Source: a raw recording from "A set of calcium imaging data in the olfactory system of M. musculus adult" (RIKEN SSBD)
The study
Two-photon GCaMP imaging in living mice of sensory neurons, their axon terminals in glomeruli, and mitral/tufted (M/T) cells, comparing activity during nasal airflow and during odors at several dilutions.

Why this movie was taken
It is one of many recordings, a benzaldehyde 1:100 exposure (odor and dilution inferred from the label) in a tracheotomized mouse under artificial sniffing, one cycle per 0.6 s (inferred). GCaMP3 reports calcium in M/T cells, probably dendrites in glomeruli (inferred). Both panels show the same 493 x 24 µm strip, 0.66 µm per pixel, enlarged 3x. Top: fluorescence in gray. Bottom: dF/F against the 48-53 s mean: black no change, red +30%, yellow +80%, white +150% or more, blue -25%, cyan -50%; 4 µm blur, detector offset not subtracted. The 265 frames are 0.105 s apart, each the mean of 3 scans, covering 48.0-75.8 s of an 81 s recording. Exposure lasts 12 s; its times were not recorded, and about 55 s is only an estimated onset. No motion or bleaching correction; no breathing trace.

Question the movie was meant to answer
Does M/T calcium signal change around the odor exposure, and if so where along the strip, when, in which direction, and with any relation to the sniff cycle?

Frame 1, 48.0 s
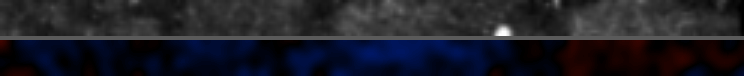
Mitral and tufted cells, the output neurons of the olfactory bulb, send apical dendrites into glomeruli, where axons of sensory neurons sharing one odorant receptor release glutamate onto them. Local periglomerular and short-axon cells shape that input, largely through inhibition, so an odor can raise or lower M/T firing. GCaMP3 follows the resulting calcium, with a lag of some hundreds of milliseconds that smooths fast rhythms. Airflow alone can also drive the pathway, since many sensory neurons respond to mechanical stimulation as well as odorants; here artificial sniffing probably delivers that drive every 0.6 s. The experiment asks how benzaldehyde changes this ongoing activity.

The strip is in its pre-odor state, if the estimated onset is right. Two broad patches of brighter neuropil, probably dendritic tufts of separate glomeruli, flank a darker gap beside one very bright compact body, perhaps a strongly labeled or calcium-loaded cell. Calcium in the central patch sits modestly below its own 48-53 s mean, while the patch across the gap sits slightly above, so the two are not fluctuating in unison. That could reflect different sniff phases or activity levels, but slow drift or tissue motion could do the same, and one frame cannot separate these.

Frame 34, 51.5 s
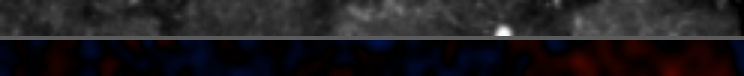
M/T dendrites are firing rhythmically before the odor, with no sustained response. Calcium in both glomeruli swings every 0.60 s, by about 8% from trough to peak in the central one and 5% across the gap. This matches the presumed sniff cycle. The two are nearly in antiphase: the glomerulus across the gap peaks about 0.3 s after the central one, so at 51.5 s it is high while the central one is low.

Airflow through the nose probably drives this through mechanosensitive or odor-sampling sensory axons. In other mice, sensory input and many tufted cells lock to respiration, while mitral cells lock less often and at a different phase (PMC7378796). Different receptors, local inhibition or a different mix of mitral and tufted dendrites could therefore set the lag. Tissue motion is a poor explanation, because the bright body shows no matching change in position or brightness.

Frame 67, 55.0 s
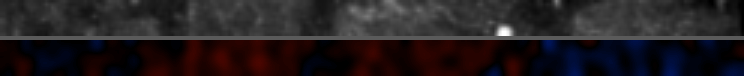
M/T dendrites keep their sniff-paced baseline rhythm, and no sustained odor response has begun by 55.0 s. The central glomerulus is about 5% below its mean at 54.0 s and 4-6% above it at 54.8-55.0 s. The glomerulus across the gap does the opposite, about 3% above and then 3% below. A third, dimmer patch on the central glomerulus's other side, probably another glomerulus, follows roughly the central rhythm.

The opposite signs at 55.0 s therefore continue the antiphase firing seen since the start, rather than marking odor-driven excitation of one glomerulus and suppression of the other. Lateral inhibition could help keep the two out of phase, but calcium alone cannot show that. The third glomerulus stays about 4-5% raised for roughly 0.3 s at the end, no higher than its earlier peaks, so this is not clear evidence of odor. The steady timing makes slow drift or a depth shift unnecessary as explanations.

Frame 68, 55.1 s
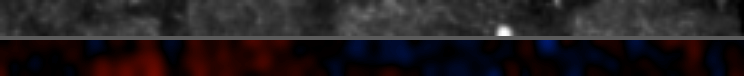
M/T dendrites in a small, separate patch of neuropil beyond the third one, probably another glomerulus, begin to gain calcium. Its signal steps from about 1% to 9% above baseline within one 0.1 s frame, more than its small baseline swings, and the dark gap beside it becomes clearer. One frame is thin evidence, but this could be the first sign of benzaldehyde-driven glutamate release there.

The other glomeruli are still in their airflow rhythm. The central one falls from about 4% above its mean to 2% below, while the one across the gap recovers from its low to its mean. This is the next half-cycle of the alternation already seen at baseline, and the indicator has followed changes of this size and speed in every sniff. It needs no depth shift or new inhibition to explain it. The third glomerulus stays about 5% raised.

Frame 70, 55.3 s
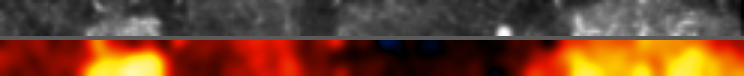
M/T dendrites in two widely separated glomeruli are now strongly activated, most likely the start of the benzaldehyde response. The small far glomerulus climbs steeply to about 100% above baseline. The glomerulus across the gap follows about 0.1 s later, starting in a few bright strands, probably individual dendritic branches, before most of its tuft reaches roughly 60-80%. A small process beside the bright body rises to about 30%, the third glomerulus to about 20%, and the dim neuropil beyond the far glomerulus to about 17%. The central glomerulus stays near baseline.

Such a fast, uneven rise suggests synchronized M/T firing driven by glutamate from odorant-sensitive sensory axons, perhaps within one inhalation. The lag could reflect weaker receptor affinity or local inhibition. Borders and the bright body stay put, so motion is a poor explanation, and airflow alone produced swings of only several percent in the earlier sniffs. The continued climb supports reading the far glomerulus's first brightening as activity.

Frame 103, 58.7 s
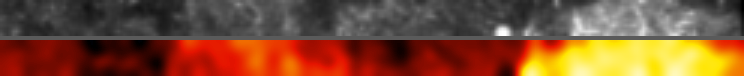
M/T dendrites in different glomeruli show distinct response time courses to what is probably the same ongoing odor. Calcium in the small far glomerulus nears or exceeds +150% by 55.8 s, declines from about 56.4 s and is only about 9% above baseline by 58.7 s. The glomerulus across the gap also exceeds +150% in places, then settles to deep swings in every sniff, roughly +60 to +105%. The third glomerulus reaches a first peak within half a second, then swings around +45%. The small process beside the bright body peaks near +130%, and the neuropil beyond the far glomerulus near +30%. The central glomerulus gains about 15%, starting with the others.

The far glomerulus fades over about two seconds, slower than GCaMP3's decay of a few hundred milliseconds, so its drive probably wanes gradually. Sensory adaptation, presynaptic inhibition or local inhibition of M/T cells could cause this. In other mice, glutamate input itself can adapt in some glomeruli while building up in others (PMC8059884). Odor loss or bleaching should not silence one glomerulus selectively.

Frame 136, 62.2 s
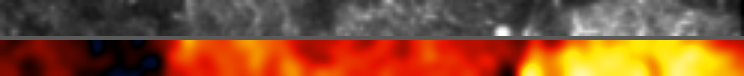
M/T dendrites in the central glomerulus strengthen their response during the odor. Averaged over each sniff, their calcium climbs from about 15% above baseline near 58 s to about 25% by 61 s and then levels off, with a sniff-paced swing of about 12% on top. Meanwhile the glomerulus across the gap holds a steady average near +77%, swinging between about +55 and +100%. The third glomerulus holds near +43%, the neuropil beyond the far one near +17%, and the far one stays within a few percent of baseline. The process beside the bright body slowly weakens.

This slow rise probably means input or excitability is still changing. Facilitating sensory input or relaxing local inhibition could cause it. The far glomerulus's silencing came first, which would fit reduced lateral inhibition, but order alone does not show cause. The odor also reshaped sniff timing: the glomerulus across the gap now peaks only about 0.15 s after the central one, not the 0.3 s seen before odor, and the third peaks earliest.

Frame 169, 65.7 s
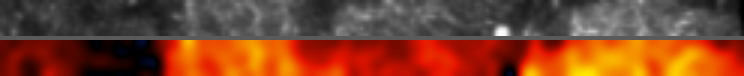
M/T dendrites across the gap sustain their odor response, firing in a strong burst each sniff. Their calcium swings between about +55 and +105% every 0.6 s while the average stays near +80% from 62 to 65.7 s; the last moment falls in a trough. The central glomerulus also holds, near +24%, with small swings. The third glomerulus averages about +45% and slips slightly near the end. The process beside the bright body declines most, from about +85% to just over +50%, and the far glomerulus remains at baseline.

The sustained bursts suggest that each inhalation still brings fresh benzaldehyde to sensory neurons serving the glomerulus across the gap, with little adaptation in this interval. The weakening process could adapt or receive growing inhibition. A falling odor concentration has no clear support, because the strongest glomerulus does not fade. The bright body does not share the 0.6 s brightness swing, so motion would not explain bursts this large.

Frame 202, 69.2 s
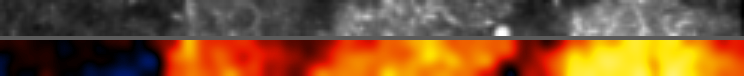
M/T dendrites switch abruptly into a new pattern at about 67 s, probably because benzaldehyde ends. The neuropil beyond the far glomerulus falls from about +15% to +5% within half a second, the third glomerulus drops to about +25% by 68.1 s, and the process beside the bright body falls toward +20%. The central glomerulus does the opposite, climbing from about +20% to +50% by 68.0 s and holding there, its largest response so far. Its sniff rhythm nearly vanishes. The glomerulus across the gap gives one slightly larger peak, about +113% against +100-105% before, misses its deep trough, and then declines with swings half as large. The far one slips a few percent below baseline.

The switch comes 12 s after the first activation, matching the stated exposure. Release from odor-driven inhibition could cause the central off-response, while the falling glomeruli lose odor drive. In other mice, some M/T cells respond to drops in odor concentration (PMC6397952). A valve-related airflow change is an alternative.

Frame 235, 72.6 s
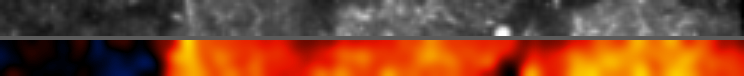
M/T dendrites keep firing above baseline after the probable odor end, while the central off-response fades slowly. Averaged over each sniff, the glomerulus across the gap declines from about +65% to +47%, still bursting with swings of 20-25%. The central glomerulus eases from about 54% to 44% with little sniff rhythm. Known GCaMP3 decay is too fast to explain an elevation of several seconds, so continuing activity is likely. Lingering odor, airflow drive or recurrent excitation among M/T cells could sustain it.

The third glomerulus recovers from its offset drop, from about 33% to 40%, most along its outer edge. The process beside the bright body also revives, from about 20% to 40%, and regains a sniff rhythm. Their fall and recovery fit a transient inhibition after the odor, or a return of airflow drive; slight depth shifts could contribute. The far glomerulus stays about 4-5% below baseline, so it shows no rebound.

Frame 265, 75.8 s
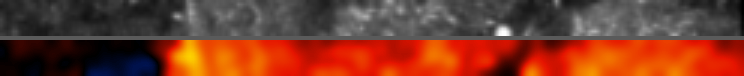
M/T dendrites have not returned to baseline by the end, about 8.5 s after the probable odor end. The glomerulus across the gap now levels off, averaging about +45% and swinging between roughly +30 and +60% with each sniff. The low at 74.7 s is a trough of this rhythm rather than a lasting fall. The central glomerulus continues to weaken, to about +34%, and has little rhythm left. The third glomerulus edges up to about +44%, highest along its outer edge at around +60%, and the process beside the bright body stays near +45%. The far glomerulus sits about 6-8% below baseline.

The persistent bursts across the gap suggest that each air cycle still drives M/T cells more strongly than before the odor, through lingering benzaldehyde or raised excitability. The smooth central decline looks more like sustained firing running down. Bleaching would lower signals and cannot explain the elevation, though it might contribute to the far dip. Slight depth drift might add to the third glomerulus's edge.

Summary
Mitral and tufted cells receive glutamate from sensory axons in glomeruli, while local inhibition shapes their output; GCaMP3 reports the resulting calcium. Before odor, M/T calcium swung by several percent every 0.60 s, with the central glomerulus and the one across the gap nearly in antiphase. From about 55.1 s, the far glomerulus and, 0.1 s later, the one across the gap activated strongly. The far one neared or exceeded +150% but was close to baseline by 58.7 s. The one across the gap settled to sniff-paced bursts between about +55 and +105%, with a steady average near +80% until 67 s. The third averaged about +45%; the central one started near +15% and strengthened to 25% by 61 s; a process beside the bright body peaked near +130% and slowly weakened. Around 67 s, probably at odor end, the central glomerulus rose to over 50% within about a second. The third, the process and the neuropil beyond the far glomerulus fell, and the glomerulus across the gap gave one slightly larger burst, then declined. Three glomeruli remained about 35-45% above baseline at 75.8 s. Adaptation, inhibition and rebound are plausible causes, but M/T calcium alone cannot separate them.

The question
The movie answers most of it. Calcium clearly changes around the probable exposure: 55.3-55.8 s shows the rapid onset, 58.7 s the divergence between glomeruli, and 67-68 s the second transition. The transitions lie 12 s apart, matching the exposure, and three repeat trials of this field show the same sequence and spacing. Increases dominate; the far glomerulus rises briefly, then drifts to 5-8% below baseline, a dip also seen in the repeats, though bleaching or depth could contribute. A 0.60 s rhythm, matching the presumed sniff cycle, is present before, during and after odor. It grows about eightfold across the gap during odor, differs in phase between glomeruli, and is nearly absent from the central off-response and the far glomerulus's large response. Its timing relative to inhalation is unknown without a breathing trace, and exposure times were not recorded. Without an air-only trial, odor causation is strongly suggested but not proven.

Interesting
1. The far glomerulus responds first but fades within about 3.5 s, without a clear sniff rhythm, while others burst with every cycle. This could mean strong input that saturates the indicator and then adapts, or selective inhibition. I am confident of the time course, unsure of its cause. Imaging sensory terminals alongside M/T dendrites, with and without GABA-B block, would help separate these.

2. Odor changes sniff timing. The glomerulus across the gap lags the central one by about 0.3 s in clean air but 0.15 s during odor. Odor input may replace airflow input, or inhibition may shift. I am confident of the shift, which also appears in a repeat, but not of the mechanism. A breathing trace and graded dilutions would test it.

3. The central glomerulus's main response comes at odor end, is smooth, and outlasts it by at least 8.5 s. Release from inhibition, recurrent excitation or lingering odor could sustain it; a valve-related airflow change could trigger it. I am fairly confident it is real because the repeats show it. Varying odor duration, blank-valve trials, recording odor concentration and stopping airflow after odor would test this.

